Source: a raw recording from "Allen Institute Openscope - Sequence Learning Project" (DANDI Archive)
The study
Head-fixed mice on a running wheel passively watch three 2 s natural movie clips (A, B, C) while two-photon microscopy images four visual cortical areas at two depths each. Random-order sessions precede and follow training in the fixed order A-B-C. The study asks whether cortical neurons come to predict a learned sequence, and whether this is common to several areas.

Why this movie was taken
It is one excerpt of many, not chosen for its content, from a training session (A-B-C repeats 234-244 of 500, 23 min in; two earlier training sessions on record). Awake male mouse, 145 days old, Cux2-CreERT2;Camk2a-tTA;Ai93; anteromedial visual cortex (AM), 289 µm deep. GCaMP6f in upper-layer excitatory neurons brightens when a cell fires. Left: fluorescence, fixed contrast. Right: same field, dF/F against each pixel's median in this clip, 0% (black) to +70% (white); decreases are not shown. Flickering speckle is noise. Clip 0-59.32 s, 142 frames, about 0.42 s apart, each averaging 4 raw frames, smoothed; 1.21 µm per pixel. Clips run back to back: A starts at -1.2, 4.8, 10.8 s and so on every 6 s; B follows 2 s later, C 4 s later. Mean running speed is 14-25 cm/s until about 18 s, near zero until about 57 s, then 31 cm/s.

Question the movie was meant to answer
Which cells change in brightness, when, and is there any relation to the clips, their order or running?

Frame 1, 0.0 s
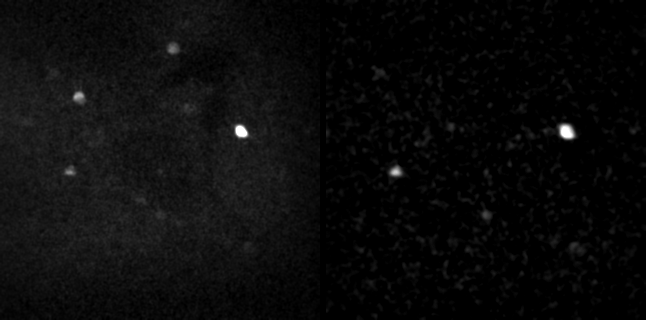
Upper-layer excitatory neurons in area AM, a higher visual area, receive input from primary visual cortex, recurrent input from neighbours and feedback from other cortical areas. At this depth they may be deep layer 2/3 or layer 4 cells, since this driver labels both and 250-365 µm has been used for layer 4 in mouse visual cortex (PMC5604087, PMC10560757). When such a cell spikes, calcium enters through voltage-gated channels and binds GCaMP6f, which brightens quickly and then fades, usually over several hundred milliseconds, so a bright soma reports recent firing rather than single spikes. In other work, upper-layer firing is sparse, and locomotion changes the gain of many visual cortical cells. The well-trained A-B-C order asks whether these neurons carry expectation as well as image content; here the mouse's stop near 18 s also lets running vary while the clips repeat.

Now, 1.2 s into clip A with the mouse running, the population is mostly quiet. One neuron, the brightest, carries a large calcium load that saturates the dF/F scale, and a second, across the field, is more weakly raised. Two other somata are plainly visible in raw fluorescence but show no dF/F rise, so they are near their own medians; their steady brightness may reflect high resting calcium or more indicator, and does not show that they are firing now. Most other neurons are probably too dim at rest to see. The raised pair could have responded to clip A, to running, or fired spontaneously; only repeats can tell.

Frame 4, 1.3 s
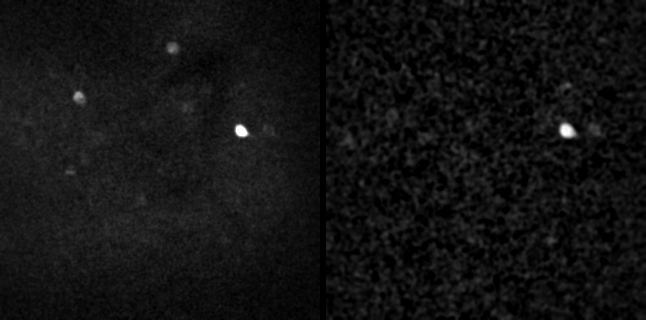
The weaker neuron has stopped firing, or nearly so, and is clearing its calcium. Its dF/F falls by more than half within 0.4 s and is lost in the noise by 1.3 s, as expected when pumps and exchangers remove calcium and GCaMP6f unbinds it. Its spikes therefore came mainly before or around the start of this excerpt, during clip A. The brightest neuron instead stays at or near saturation through the A-to-B switch at 0.8 s. It may still be firing, or it may have fired before the excerpt and be clearing an unusually large load; its dendrites do not stand out, and the outer part of its soma, which is below saturation, is already dimmer than at 0 s, which favours clearing.

A dim neuron beside it rises faintly at 0.8 s and is still raised at 1.3 s, in both raw fluorescence and dF/F, perhaps a weak response near B onset. At 1.3 s the background also lifts across the field, by broadly similar amounts over tissue, a blood vessel and the dim margins. Neuropil activity should be much weaker over a vessel, so light from the monitor reaching the detector is the likelier cause.

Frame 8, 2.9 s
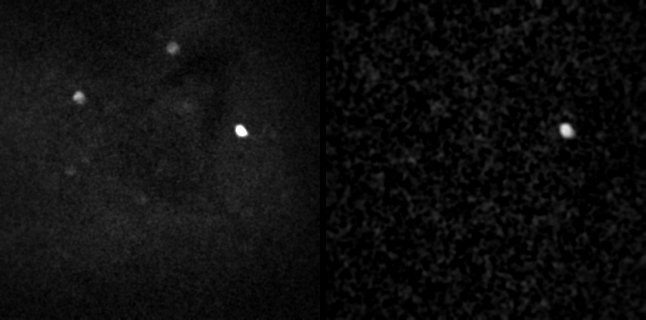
The brightest neuron is now losing calcium faster than it gains it: its dF/F slips just below saturation by 2.5-2.9 s, after staying high through most of clip B. The decline is gradual and no dendrites light up, so it may simply be clearing an earlier burst; its brightness during B does not show that it fired in B. Its dim neighbour fades back into the noise, so that response was short.

Late in the first half of B, at 1.7 s, another neuron near the field centre fires briefly, probably a few spikes, and has mostly cleared by 2.1 s. At about the same time a thin, beaded process, roughly 100 µm long, lights up below it, peaks near 2.1 s and is gone by 2.9 s. It is probably an axon or dendrite of an active cell, with no visible link to that soma.

The background dips at 2.5 s and recovers, equally over vessel and tissue, again as expected of changing monitor light rather than of neuropil. C began only 0.1 s ago, too soon to judge responses to it.

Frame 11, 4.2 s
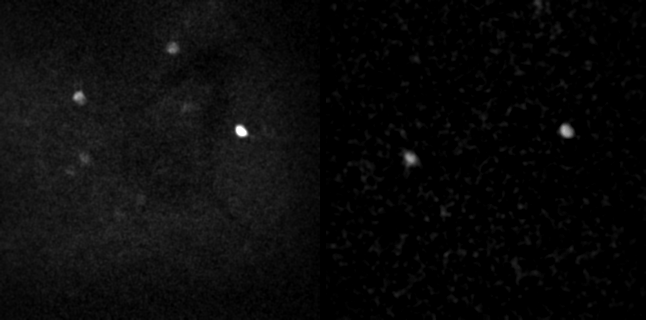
Another upper-layer neuron, across the field from the brightest one, starts firing during clip C. Its soma is near the noise at 3.4 s, 0.6 s into C, then rises clearly at 3.8 s and further by 4.2 s in both raw fluorescence and dF/F. A rise over two frames suggests several spikes or continued firing rather than one spike. The delay fits a feature midway through C better than the switch itself, but spontaneous firing remains possible. It lies about 25 µm from the cell that was fading at the start, which stays quiet, so these are two neurons and C tuning of this one is still open.

The brightest neuron declines only gradually through C. GCaMP6f would normally clear faster than this after spiking stops, so the cell is either still firing at a falling rate or clearing calcium unusually slowly.

Background dF/F drops across the field by 4.2 s. The new soma rises against that drop, so its response is local.

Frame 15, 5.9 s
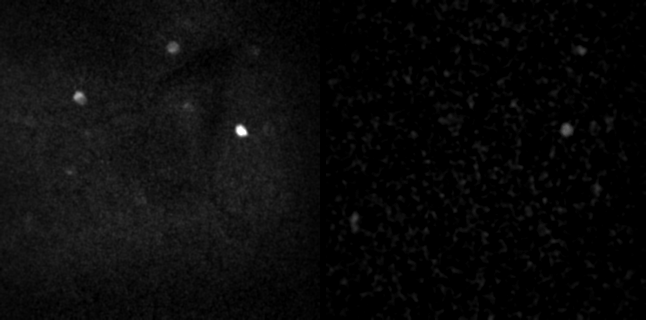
The neuron that fired midway through C has stopped and is clearing its calcium: its dF/F more than halves by 4.6 s, while C is still playing, and is nearly lost by 5.0 s. A short burst followed by GCaMP6f decay fits; the next C will test whether it recurs. The neuron near the field centre that fired in B at 1.7 s brightens again, more weakly, at 4.6 and 5.0 s, spanning the C-to-A switch. A did not start this second rise, and two rises at different clip times argue against tight tuning.

The brightest neuron keeps declining without a rebound after A begins at 4.8 s. At 5.9 s, 1.1 s into A, it is well below the saturated level it had at nearly the same point in the previous A, with the mouse still running. Neither A nor running alone therefore explains its activity; slow clearance of one earlier burst, or a burst winding down, fits better.

Background dF/F rises just after the C-to-A switch, at 5.0 s, over the vessel and dim margins as well as the tissue, so it need not be neuronal. Faint new spots at 5.9 s are too weak to assign to cells with confidence.

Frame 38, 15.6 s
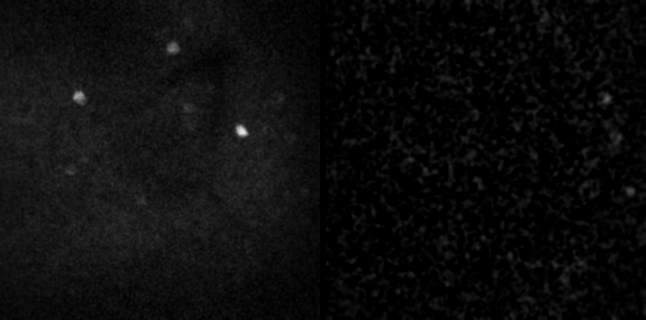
The brightest neuron has come back to its median while the mouse is still running: it no longer stands out in dF/F after about 9.7 s, so running alone does not sustain its activity. Its soma stays the brightest in raw fluorescence, reflecting a high resting signal, as in the two steady cells.

Another upper-layer neuron then fires strongly in clip A. Absent at 10.9 s, it saturates by 11.4 s, 0.6 s into A, and faint processes appear beside it; it peaks near 11.8 s, is fading by 12.6 s, before B begins, and is essentially clear by 14.7 s. It showed no such response 1.1 s into the previous A, so it is either an unreliable A response or spontaneous. Late in A, a diffuse patch at 12.6 s probably reports neurites or an out-of-focus soma. Other somata or neurites flash weakly for a frame or two, at 9.3 and 10.1 s in C and several at once at 13.9 s in B, as sparse firing would give.

No comparable mid-C response appears at 9.7 or 10.5 s, weakening C tuning of the earlier cell. Faint somata now, 0.8 s into C, remain uncertain. The background keeps the same sequence of rises and falls in each clip and moves equally over vessel and tissue, which points to monitor light.

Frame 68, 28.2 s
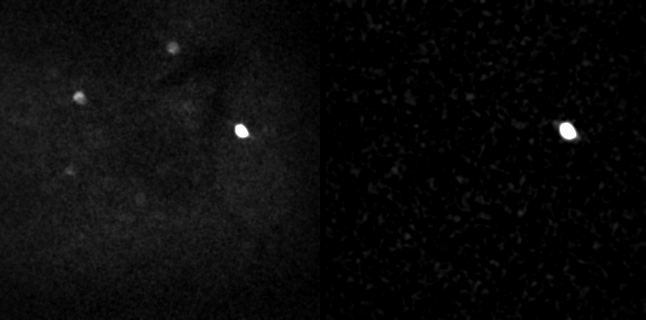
The brightest neuron has fired a new burst, strongly enough to load its dendrites, and with the mouse almost still. Running is therefore not needed. Near baseline 0.8 s into clip A (23.6 s), its soma saturates by the next frame, 1.2 s into A (24.0 s), and in that same frame calcium fills branches reaching over 100 µm, peaking near 24.8 s. At this depth the in-plane branches are probably mostly basal dendrites. Such widespread filling suggests back-propagating spikes opening voltage-gated calcium channels, as known in layer 2/3 pyramidal cells (PMC8979587), rather than one local synaptic input.

The burst continues into B. The dendrites lose more than half their signal by 25.7 s, then brighten again at 26.1 s, 1.3 s into B, while the unsaturated edge of the soma also rises; the cell has fired another volley. The branches then empty by early C, while the soma remains saturated at 28.2 s. Thin branches clear calcium faster because they have more membrane per volume, so here they show when the cell spikes better than the soma does. Slow somatic clearance, heavy indicator load or the display limit could each keep the soma bright.

At least two other A presentations gave no such onset, so A alone is not sufficient. The background again rises in B and falls late in C although the mouse has stopped, so running-related focus shifts do not explain it; monitor light still does.

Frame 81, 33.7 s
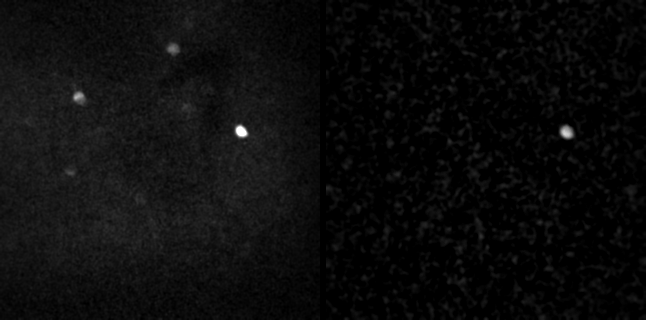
The brightest neuron is slowly clearing its large calcium load, and the next clip A does not restart it. Its soma is still saturated when A begins at 28.8 s, but the saturated area shrinks through A, the unsaturated edge of the soma falls steadily, and the dendrites do not refill. It slips below the display limit midway through B and falls further by 0.9 s into C. Clip A in this fixed order therefore does not reliably drive the cell, even with the mouse almost still.

The fall has a time constant of about 3.5 s, close to that of the decline at the start of the excerpt, and far longer than GCaMP6f usually needs. Tapering spikes could do this, but the repeat at the same rate, with empty dendrites, makes slow clearance or heavy calcium buffering in this bright cell likelier.

No other soma fires strongly; the neuron that was fading at 0 s shows one weak, single-frame rise at 30.7 s, late in A. The background is low late in C and 1.1 s into A, high 1.2 s into B, and low again at C onset. This pattern repeats with each cycle and has the same size in bright tissue, dim margins and vessels, so it is most probably monitor light reaching the detector.

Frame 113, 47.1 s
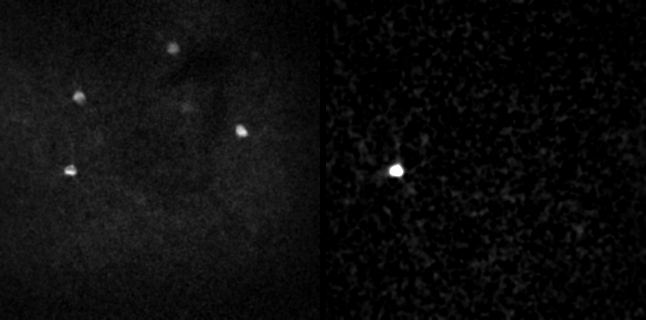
The neuron that was fading at the very start is now firing strongly again, in a series of surges, while the mouse is almost still. Its soma, invisible in dF/F 1.3 s into clip A, emerges around B onset (42.9 s) and strengthens by 43.3 s. It falls to about half by the end of B, recovers at 45.0 s, just after C onset, and saturates by 45.9 s, 1 s into C. It dips once more and then makes its largest rise by 47.1 s, 0.3 s into the next A. Each rise needs new spikes, so the cell fires repeatedly across B, C and A. Image content, recurrent input or spontaneous bursting could each drive it; the late-C surge began before A, but anticipation of A cannot be inferred from one presentation.

A separate neuron, the one that fired midway through C at 4.2 s, fires a similar short burst at 37.9 s, 1.1 s into B. One burst in C and one in B argue against tuning to C. A diffuse patch across the field from the brightest neuron also lights up early in A (35.3-35.8 s), probably neurites of active or out-of-focus cells, and a weak soma is raised from A onset at 40.8 s into early B.

The brightest neuron is back at its median by about 39.5 s, and neither the A at 34.8 s nor that at 40.8 s reactivates it, so A is again insufficient. The new soma rises locally, independent of the background.

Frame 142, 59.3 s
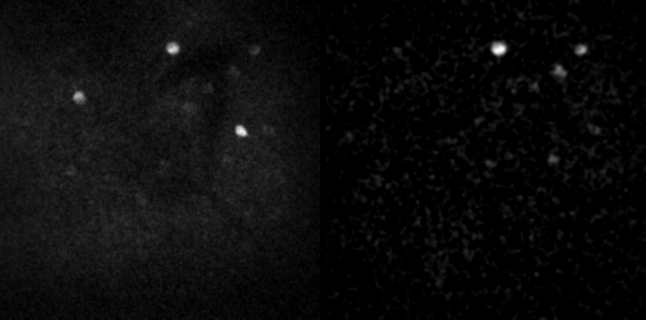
Several upper-layer neurons fire within about 2 s of each other, near when the mouse resumes running. One of the two steadily bright cells, not the brightest neuron, is quiet 0.3 s into C (57.2 s). By 57.6 s its soma saturates in dF/F and calcium fills dendrites over 100 µm long, probably from back-propagating spikes. Its bright rest was therefore compatible with strong firing. The branches nearly empty by 58.5 s and the soma loses about two-thirds of its peak rise by 59.3 s, roughly three times faster than in the brightest neuron, so that cell's slow decay is not general.

A soma across the field fires briefly at 58.1 s, the brightest neuron's dim neighbour at 58.5-58.9 s, and two others by 0.4 s into A. Running onset or arousal may recruit them, but C and A overlap it, and earlier steady running was mostly quiet.

The neuron with repeated surges stays saturated into A, then clears with a time constant of about 1 s and is nearly at rest by 50.5 s. It does not repeat its late-C surge in the next C, weakening anticipation of A. Several weak somata rise together within about 0.1 s of A onset at 53.0 s and soon fade; one of them was also raised at the A onset at 40.8 s, but not at the A between. The background again rises early in B and C, most probably monitor light.

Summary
Upper-layer excitatory neurons in AM, deep layer 2/3 or layer 4 at this depth, combine visual, recurrent and feedback input. Spikes admit calcium, which GCaMP6f reports, so each soma's brightness outlasts its firing. Activity was sparse: most cells stayed quiet while a few fired isolated bursts. The brightest neuron was already loaded at 0 s, with no dendrites visible, and faded by about 10 s, probably clearing a burst fired before the excerpt. It burst again abruptly at 24.0 s, midway through A and with the mouse almost still. Calcium filled its dendrites at once, a further volley refilled them at 26.1 s in B, and the soma then faded smoothly until about 39 s. A second neuron, fading at 0 s, fired repeated surges from B onset (42.9 s) through C into A, largest at 47.1 s. A third fired in C (3.8-4.2 s) and again in B (37.9 s), and a fourth in A (11.4 s). As running resumed, several somata fired at 57.6-59.3 s, including a steadily bright cell whose dendrites also filled. The diffuse background rose and fell with the clips, most probably because monitor light reached the detector.

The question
The movie answers this partly. It shows which cells brightened and when, but no cell was convincingly locked to a clip; the best candidates rest on two or three weak events among many cells. The brightest neuron started once, at 24.0 s in A, and showed no clear new onset in the other complete A presentations, though saturation could hide a small one at 28.8 s. In two other sessions of this mouse the same cell, recognised by its dendrites, started bursts during a grey screen and during C, so A is not required. The neuron that fired in C later fired in B, and the responses at 11.4 and 46-47 s did not reliably recur. Running was neither necessary (24 s) nor sufficient (about 10-18 s) for the brightest neuron. The cluster at 57.6-59.3 s suggests recruitment by running onset or arousal, but it is a single event overlapping C and A. Order and prediction cannot be tested here, because order never varies.

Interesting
1. The brightest neuron fell with a time constant of about 3.5 s both times, running or still, against about 0.5-2 s in four other cells. Slow clearance, from strong buffering, heavy indicator load or poor health, now seems likelier than tapering spikes. Moderate confidence. Cell-attached recording during imaging would separate spiking from clearance; nuclear indicator filling would suggest an overloaded cell.

2. Two neurons filled dendrites over 100 µm long, which cleared before their somata. In the brightest neuron the branches dimmed and refilled within its burst while the displayed soma stayed saturated, so dendrites revealed a later volley that the soma hid. Back-propagating bursts are probable. The refilling is clear; its cause is less certain. Faster imaging of soma and branches, with glutamate imaging, could separate back-propagation from local input.

3. The background's clip-related rhythm looks like a population response but probably is not. It accounts for about three-quarters of the background's variation, adds the same amount to bright tissue, dim margins and vessels, and has nearly the same profile in another mouse and in this mouse under random order. Fairly high confidence in monitor light; a small neuropil response beneath it cannot be excluded. Recording with the laser shuttered would test this, and weak clip-locked responses in dim cells should be corrected for it.

